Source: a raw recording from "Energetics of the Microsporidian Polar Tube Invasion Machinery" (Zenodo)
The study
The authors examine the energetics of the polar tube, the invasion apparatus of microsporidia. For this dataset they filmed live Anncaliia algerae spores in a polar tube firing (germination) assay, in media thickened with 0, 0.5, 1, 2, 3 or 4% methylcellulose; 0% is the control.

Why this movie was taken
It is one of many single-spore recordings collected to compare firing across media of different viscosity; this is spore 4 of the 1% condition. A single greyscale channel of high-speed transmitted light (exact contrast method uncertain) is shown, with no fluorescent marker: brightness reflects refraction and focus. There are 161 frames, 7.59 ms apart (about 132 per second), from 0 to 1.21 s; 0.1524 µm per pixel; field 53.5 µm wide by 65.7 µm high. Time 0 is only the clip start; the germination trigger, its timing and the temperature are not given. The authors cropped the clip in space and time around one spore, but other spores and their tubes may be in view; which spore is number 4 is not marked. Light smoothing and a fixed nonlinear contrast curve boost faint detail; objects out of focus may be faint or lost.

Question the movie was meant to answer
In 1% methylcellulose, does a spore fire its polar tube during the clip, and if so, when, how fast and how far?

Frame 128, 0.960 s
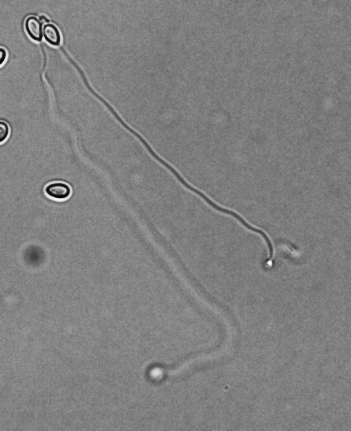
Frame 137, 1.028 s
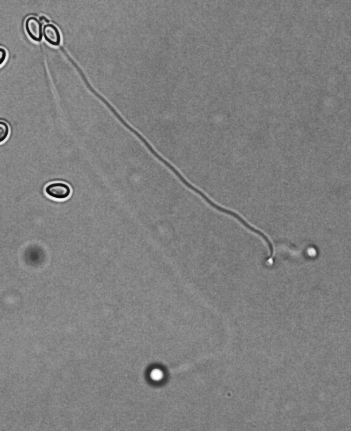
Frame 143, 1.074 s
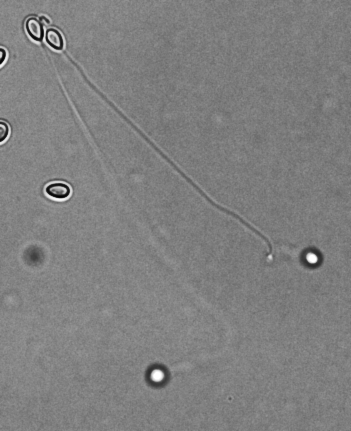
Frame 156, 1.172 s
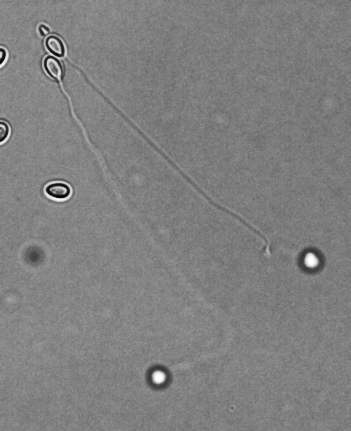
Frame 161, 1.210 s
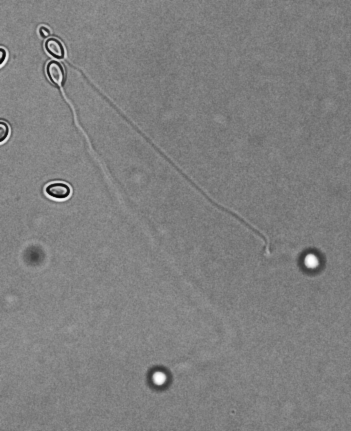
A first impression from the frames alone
Recoil is one-sided: the spore moves several µm while the sporoplasm hardly moves. Frames show: the left spore travels roughly 7 µm toward the tube, but its sporoplasm shifts only about 0.4 µm and the distal hook keeps its curve. Established knowledge: at this scale inertia is negligible, so free bodies of similar size at the two ends of a tensed filament should be drawn in by similar amounts. The asymmetry therefore needs an anchor or a tension gradient. Possibilities (inference): the sporoplasm or distal tube adheres to a surface, viscous drag along the tube holds the far end, or only the proximal tube contracts. A spore that retracts while the cargo stays in place would leave the cargo securely delivered.

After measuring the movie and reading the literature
One freed empty spore snaps towards its cargo
In one firing event, after a parasite spore had pushed its contents out through its tube, the empty shell suddenly came loose and moved about 7 micrometres along the taut tube while the delivered contents and the far bend of the tube hardly moved; what held the far end was not tested.

First, what is missing: no test here shows whether the distal tube or cargo touches glass, and tension was not measured. The cause of the one-sided motion is therefore inferred.

Microsporidian spores inject their contents through a long thin tube. Here two neighbouring spores fire and each delivers a round sporoplasm. The left spore holds its place until frame 145, appears in two positions in frame 146, and has moved 3.7 um by 147 and 6.8 um by 157. The field is still. Its sporoplasm moves 0.41 um, only about 0.16 um of it along the tube. The hook moves at most 0.07 um, by a measurement that recovers real stage drift.

The left tube had already straightened around frames 128-134 with the spore in place. So frame 146 looks like the release of a stuck spore, not the start of contraction. Spores were dried on a coverslip, which makes sticking likely, and the right spore moves from frame 141 and may have unblocked its neighbour. From frame 147, bends near the spore move 3-4 um and the motion fades by 28-30 um along the axis. This covers only motion after the jump, and the featureless distal shaft could hide sliding. The first reader expected equal approach of both ends; tube drag makes inequality unsurprising (inference). The hook's stillness while taut leans towards distal contact.

Counts narrow the claim. The full pattern occurs in 1 of 5 tubes with cargo emergence. Some approach of the spore occurs in 4 of 5: 6.8, 2.2, 3.0 and 0.8 um; in 1% spore 5 the spore does not move. The distal tube is not generally fixed: the right kink slips about 1.2 um, the curl of 1% spore 1 collapses, and the kink of 0% spore 8 comes loose. In 1% spore 1 the cargo moves 0.1-0.4 um towards the spore, and in 0% spore 8 the cargo was tracked only after most of the spore's motion.

Projection cannot create the lateral jump or hide it in a still hook, but it may distort the 13% shortening. Averaging could hide a brief hook twitch, and the clip ends while the spore still moves.

The nearest paper opened, PMC7526891, reports shortening after ejection, 3% in this species and 24% in E. hellem. What remains new is one sudden release with unequal ends and one shaft map. Source passages read do not mention it; Frixione 1992 could not be read. Secure delivery of cargo is speculation. This is a real but single, modest case.

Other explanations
(1) Firm distal or sporoplasm adhesion. For: left hook still, through the taut phase too. Against as a rule: the distal tube moves in 3 of 5 tubes. About 0.4 as main cause, overlapping the best explanation. (2) Drag along the tube alone. For: displacement fades from the freed end. Against: hook still while taut. About 0.35. (3) Only the proximal tube contracts. For: same decay profile in the one tube mapped. Against, weakly and by eye: distal slack in 0% spore 8 when its kink frees. About 0.15. (4) Tube slides back into the empty spore. Shaft bends move towards the hook and displacement falls along the shaft, but the first 3.7 um has no bend tracking. About 0.15. (5) Right spore pushes or unblocks the left. It moves from frame 141, before release; unblocking is plausible, pushing as sole cause <0.05. (6) Stage drift or splice: reference spore is still; <0.03. (7) Tilt or depth change making the tube look shorter: affects the 13% figure, and does not by itself explain the lateral spore jump; not excluded as a contributor.

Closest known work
Nearest: PMC7526891 (opened in passages). Tubes shorten after cargo ejection: 24% in E. hellem, 3% in A. algerae, 5% in E. intestinalis at 3 s; shortening in E. hellem appears distributed along the tube; cargo stays attached. Same: post-ejection shortening with attached cargo. Left as new: one sudden spore release with unequal end motion, and one map of motion along the shaft that is not uniform. PMC10931468 (opened in passages): V. necatrix tube shortens after cargo emergence, mechanical recoil discussed; no comparison of ends found. PMC10942582 (opened in passages): source paper, no recoil found. PMC7040029 (opened in passages): tube protein elasticity and tensile strength; no recoil passage found. Frixione 1992, cited by PMC7526891 in support of A. algerae shortening, could not be opened and may already describe this.

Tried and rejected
Fixed-box blob tracking: wrong boxes, discarded. Left-spore matching with the pre-release template after 153 jumps to the right spore; not used. Two scripts failed on NaN, rerun as a check. Equal-approach expectation: rejected, since it leaves out the tube's drag. Waviness alone absorbing the shortening: not supported in projection (contour/chord about 1.01 before and after). Uniform contraction: not supported in the one tube mapped, frames 147-161. My first draft said the cargo is never pulled back; 1% spore 1 shows 0.1-0.4 um towards the spore, so that is withdrawn. Limits: traces join anchor points chosen by eye; the distal ridge is faint; sham shifts move the noise too; the drift control was made when the tube had more contrast; the right kink is a fading bright spot, so its 1.2 um is approximate. The authors' crop in time ends at frame 161 with the spore still moving, so final positions are unknown.

